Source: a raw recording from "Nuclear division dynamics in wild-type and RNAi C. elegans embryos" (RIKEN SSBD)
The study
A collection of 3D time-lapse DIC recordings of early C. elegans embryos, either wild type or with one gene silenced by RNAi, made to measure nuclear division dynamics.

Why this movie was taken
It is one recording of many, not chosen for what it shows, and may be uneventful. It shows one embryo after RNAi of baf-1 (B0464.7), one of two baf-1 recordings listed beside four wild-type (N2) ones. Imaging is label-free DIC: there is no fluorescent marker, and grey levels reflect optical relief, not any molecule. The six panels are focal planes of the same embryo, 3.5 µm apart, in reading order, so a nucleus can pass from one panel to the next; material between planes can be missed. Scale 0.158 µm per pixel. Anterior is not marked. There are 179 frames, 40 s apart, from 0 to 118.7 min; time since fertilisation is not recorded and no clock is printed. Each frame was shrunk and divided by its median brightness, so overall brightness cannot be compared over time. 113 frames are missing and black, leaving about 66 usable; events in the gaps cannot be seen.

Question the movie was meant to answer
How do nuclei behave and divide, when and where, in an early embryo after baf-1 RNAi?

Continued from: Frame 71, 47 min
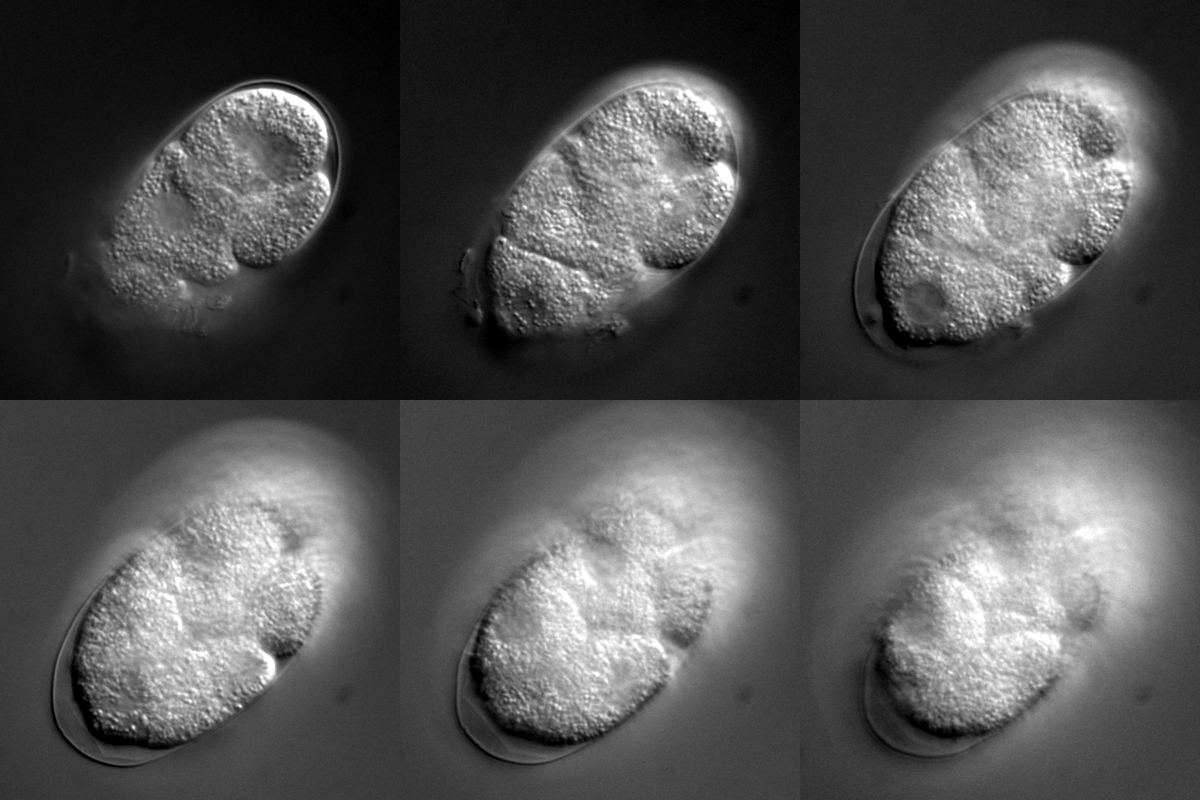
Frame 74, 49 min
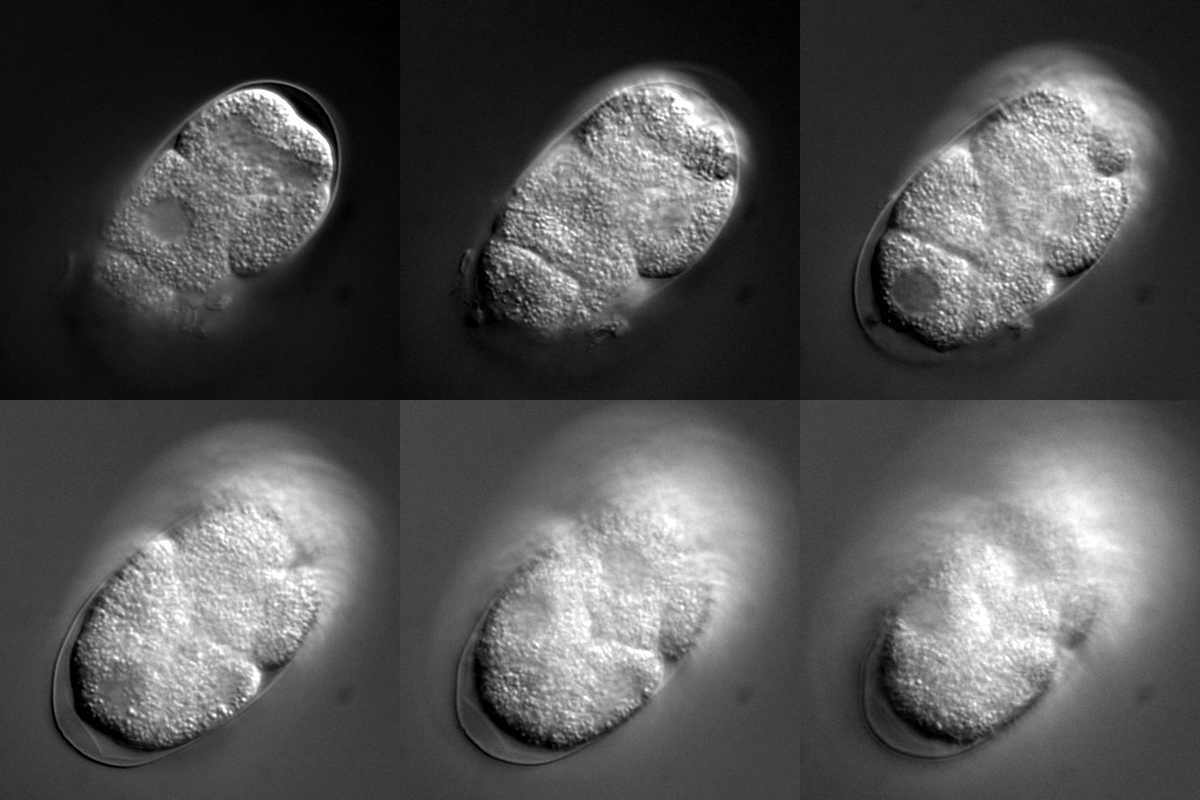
The AB daughters are now in interphase while P2 appears to be in mitosis, so the lineages remain out of step, as in wild type. The ABa daughter nearest the anterior pole has a larger, sharper nucleus in the third plane, and a presumed ABp daughter shows a crisp round one in the first. These nuclei are probably swelling by import through newly assembled pores. The ABa daughter's boundary has also changed from nearly straight to domed, suggesting it is regaining its own cortical tension after cytokinesis.

P2's round clearing has become an elongated, poorly outlined patch, and its surface has dipped away from the shell at the posterior pole. This fits envelope breakdown with mitotic shape change, perhaps early furrowing, but I see no complete cleavage. On the EMS side, the two rounded lobes remain apart, and the one nearer P2 now holds a rounded clearing in the second plane. It is probably E's re-forming nucleus, which strengthens the case that EMS has divided before P2.

Both sharp AB-lineage nuclei look single and smooth, so baf-1 RNAi still has no obvious effect on nuclear re-formation here.

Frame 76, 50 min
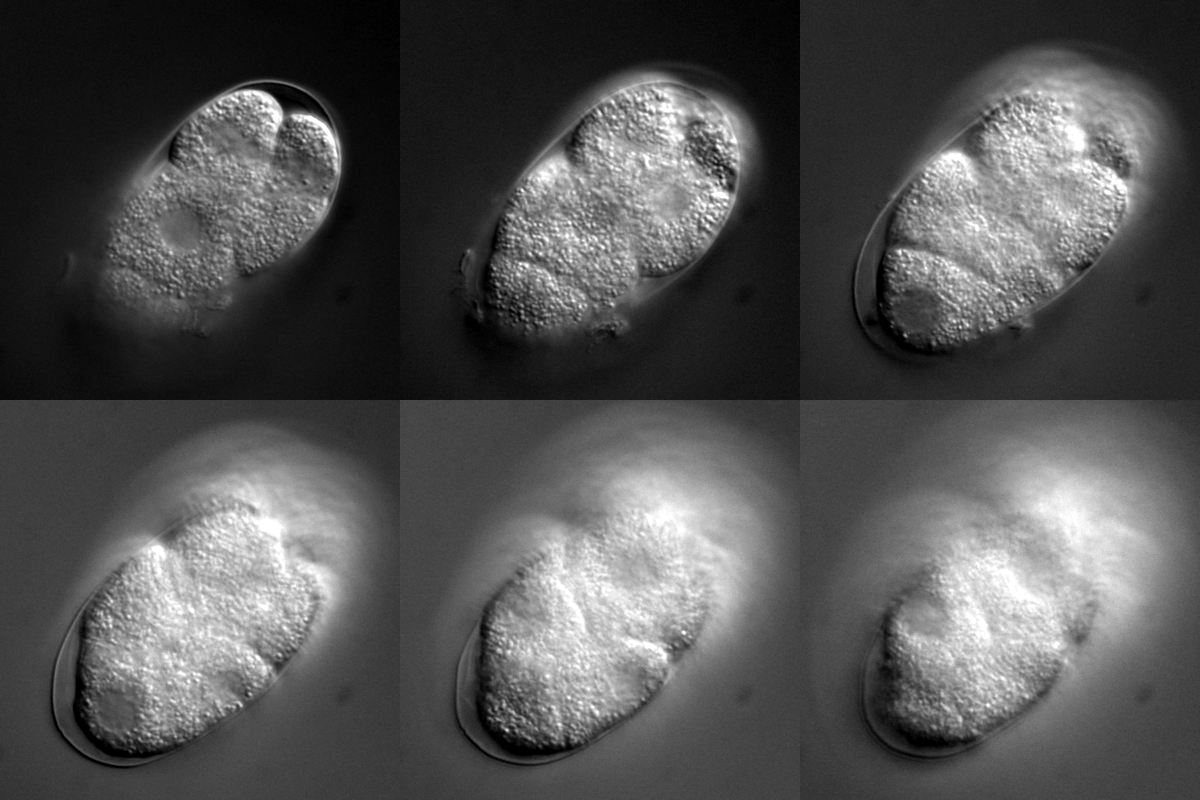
P2 is now undergoing cytokinesis, which turns the posterior dip seen earlier into a genuine cleavage furrow. In about a minute, P2's shallow indentation has become a deep cleft in the first plane, and the new lobes also look more distinct in the second and third. The speed fits a contractile actomyosin ring triggered by the anaphase spindle. The rounder lobe beside the ABp descendants is probably C, and the apparently smaller one beside EMS-derived territory is probably P3. In wild type C is the larger daughter and P3 carries on the germline, but single planes cannot settle their volumes. Complete separation is not yet visible.

Neither prospective daughter has a crisp nucleus, only hazy granule-poor patches, as expected while chromatin is being re-enclosed, so it is too early to judge any baf-1 effect. The AB-lineage nuclei remain in interphase: the ABp daughter's is still round, while the anterior ABa daughter's is now clearer in the fourth plane, suggesting it has moved deeper.

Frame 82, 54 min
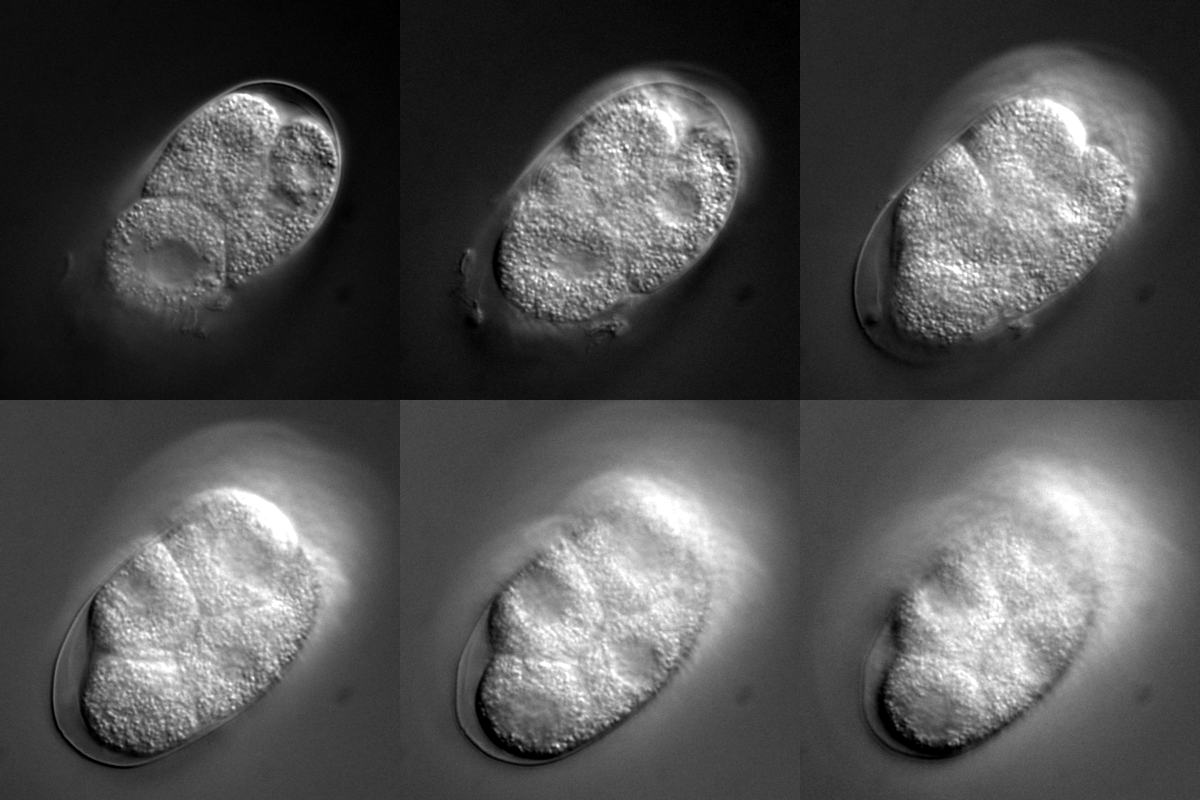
The AB descendants are now leaving interphase together while the P2 daughters complete separation. By 51 min the presumed ABp daughter still has a crisp round nucleus; by 54 min its cell has rounded up with a sharp border, and the nucleus has become a larger, elongated, hazy clearing across the first two planes. This fits late prophase or envelope breakdown with a spindle assembling, the cortex stiffening through actomyosin. The anterior ABa daughter likewise loses its distinct disc for a broad clearing in deeper planes and gains a rounder boundary. The near-synchrony is expected of AB cells; no anaphase or furrow is visible yet.

The cell beside P3, probably E, shows the opposite phase: its nucleus goes from hazy to round by 51 min and sharper by 54 min, so EMS had probably divided. Between C and P3, the cleft now reads as a cell boundary. P3 contains irregular clear patches rather than one smooth disc, which could be an early nucleus with centrosomes or abnormal re-formation after baf-1 RNAi; later rounding would favour the former.

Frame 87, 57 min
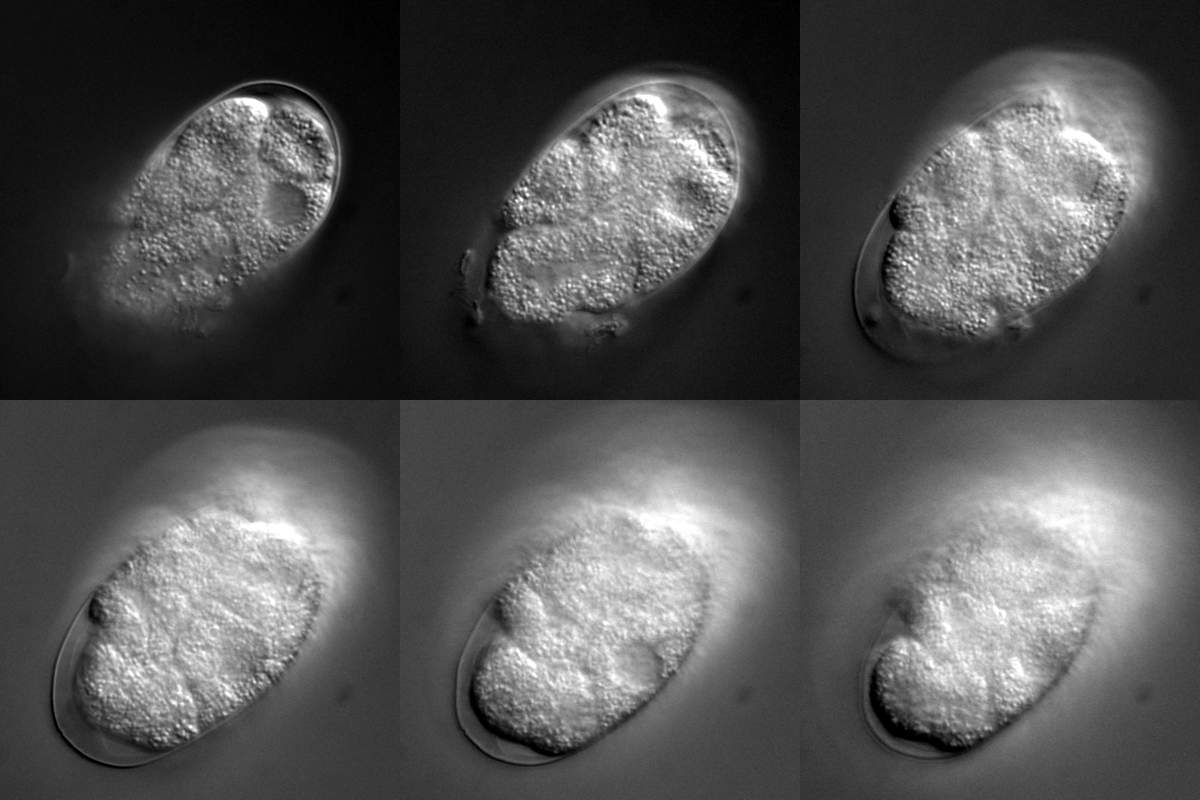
The AB cells have moved from mitotic entry into division, probably around anaphase or early cytokinesis. The presumed ABp daughter is no longer a dome around a hazy clearing. It has withdrawn from the shallowest plane and, in the second, stretches lengthwise around a long granule-poor band, as expected when an elongating spindle excludes yolk granules. Along the anterior flank, a deep notch now cuts in through the third to sixth planes, and the broad clearings of the ABa daughters have gone. It could be a cleavage furrow or existing cells pulling apart as they change shape; no daughter nuclei are resolved.

The posterior and EMS-derived cells remain in interphase. E's smooth round nucleus has risen from the second plane into the first, where a sharp cell boundary separates it from P3. P3 itself still holds an elongated granule-poor patch without a round outline, so its nuclear re-formation cannot yet be judged. A second round nucleus sharpens in the fifth plane, in the other EMS lobe, and is probably MS. Staggered timing thus persists, with no clear baf-1 defect.

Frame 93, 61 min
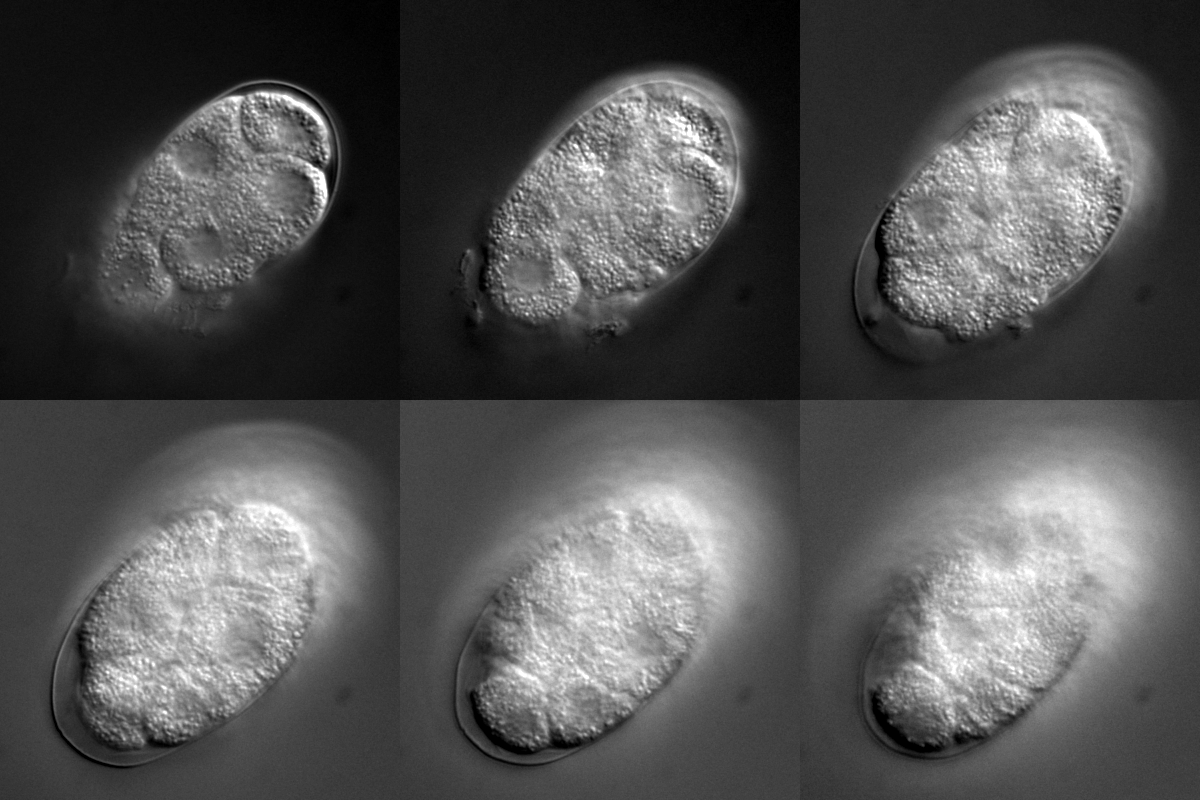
The AB lineage is completing cytokinesis and returning to interphase, probably taking the embryo toward twelve cells, though I cannot count every cell. The presumed ABp daughter furrows across its long axis at 58 min and is two cells by 59 min. By 61 min each has a round, clear nucleus, in the first and second planes. A second cleft separates rounded anterior cells in the deepest planes by 59 min. The flank cell beside the earlier notch gains its own nucleus in the third plane at 60-61 min, so the notch was a real cell boundary. It then shallows as cortical tension falls and neighbours re-adhere.

E goes the other way: after 59 min its outline domes beside P3 and its nucleus broadens into a large pale clearing, probably mitotic entry, while P3 still shows only an elongated patch. MS keeps a distinct nucleus, now seen in the fourth and fifth planes. E and MS entering mitosis after the AB cells fits the wild-type order.

The resolved AB nuclei look single and smooth; fine baf-1 defects remain untestable.

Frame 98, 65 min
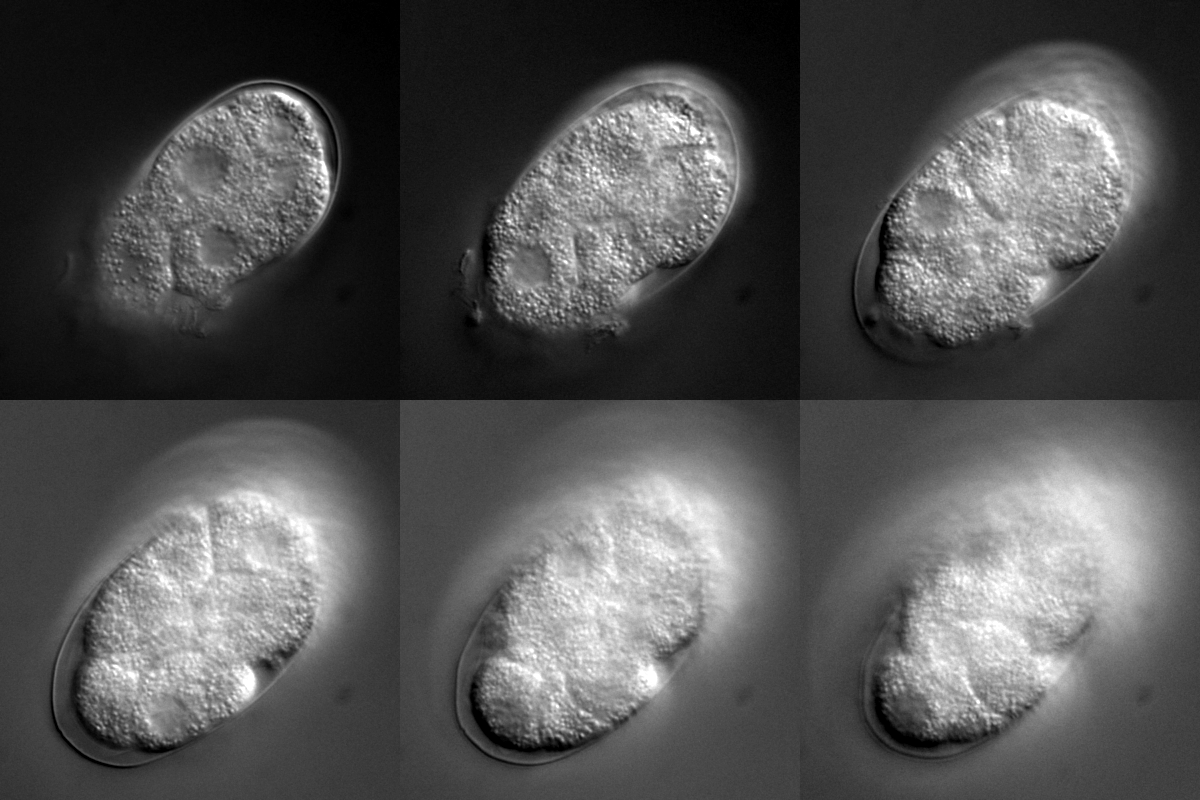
The AB descendants are settling into interphase, while the EMS daughters go through mitosis. At 61 min the two presumed ABp-derived sisters in the first two planes were rounded domes around broad clearings. By 65 min they have flattened against each other along a straight boundary, and each has a crisp, round nucleus. This fits cortical tension falling after cytokinesis, adhesion spreading the contact and the nuclei maturing. The flank AB cell's nucleus in the third plane has sharpened too, beside a distinct new boundary.

E loses its domed outline after 62 min and presses against P3 along a straight boundary, with only a haze inside. MS's nucleus, still distinct in the fourth plane at 62 min, has also gone by 65 min. Both are therefore probably in mitosis, close together in time, although no furrow is visible yet. A fluid-filled cleft opens along the ventral flank in the second to fifth planes, just where MS meets its anterior neighbours, so mitotic rounding of MS is a likely cause. The cell just anterior to P3, probably C, keeps a large sharp nucleus.

The sharp nuclei remain single and smooth, with no evident baf-1 defect.

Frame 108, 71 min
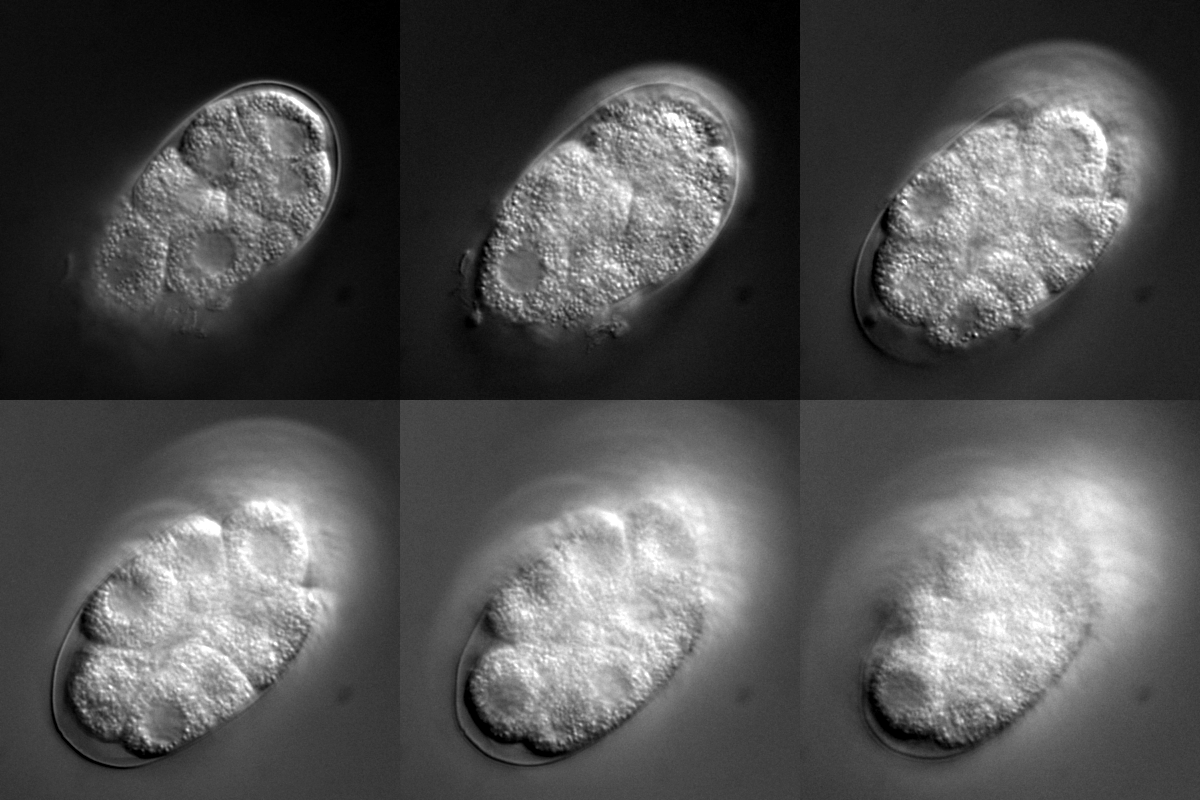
The EMS daughters finish dividing and C follows. By 66 min a deep cleft cuts E's territory through the first three planes, leaving one daughter beside P3 in the shallowest plane and the other on the ventral flank. By 71 min that flank daughter has a clear round nucleus in the third plane. Deeper, two young nuclei lie in MS's former territory in the fifth plane by 67 min, so MS has divided at nearly the same time. The earlier haze in both cells was therefore mitosis. P3's patch has rounded into a single clearing, which favours an early nucleus over abnormal re-formation.

C, just anterior to P3 in the shallowest plane, is next. Its nucleus becomes broad and elongated by 67 min as its border sharpens. By 71 min that nucleus has gone, leaving a smooth granule-poor patch and new boundaries beside a notch, so it has probably divided or is in mitosis within the gap.

The presumed ABp sisters stay in interphase with larger nuclei, and deeper anterior cells round up around broad clearings, perhaps nearing AB mitosis. The flank cleft has largely closed, so it was temporary. The resolved nuclei look single and round, still without an obvious baf-1 defect.

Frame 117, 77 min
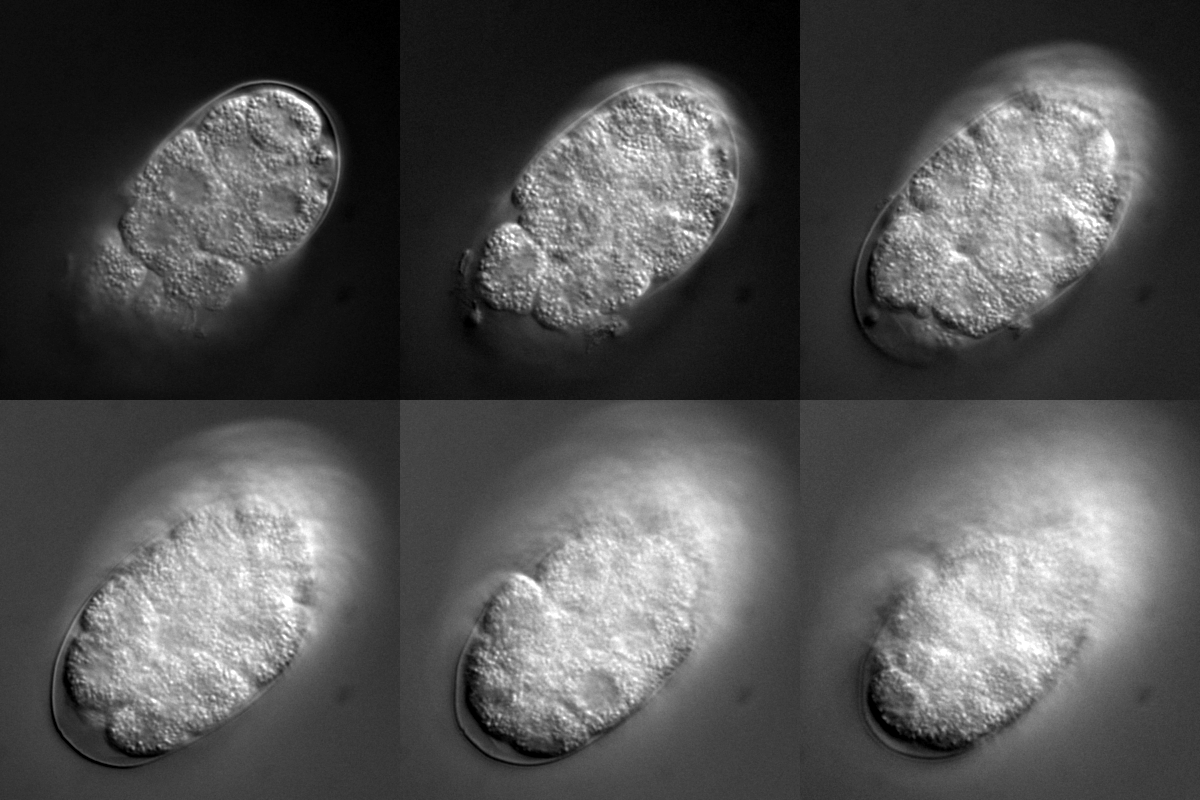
The AB lineage has passed through another near-synchronous mitosis, which would give about sixteen AB cells. At 72 min the presumed ABp sisters still have sharp nuclei, and deeper AB cells bulge around broad clearings. By 74 min the sisters' nuclei are larger and softer and one cell has rounded into a dome, as expected around prophase. By 77 min these nuclei and most clearings have gone, and new clefts carve the anterior into smaller lobes, including a rounded cell in the second plane. Cytokinesis thus fell between 74 and 77 min, about 17 minutes after the last AB round, similar to a wild-type embryo in the same set. This gives no sign of cycle arrest.

The newly cut AB cells are hazy inside, as expected while nuclei are re-forming, so this is too early to judge a baf-1 effect.

The posterior half is in interphase. Where C had only a smooth granule-poor patch at 71 min, a round nucleus now lies, supporting completed mitosis there. The two presumed E daughters have clear nuclei, one in the shallowest plane near the posterior pole and one on the ventral flank in the third. All look single, with no obvious fragments, so nuclear assembly still works at DIC resolution.

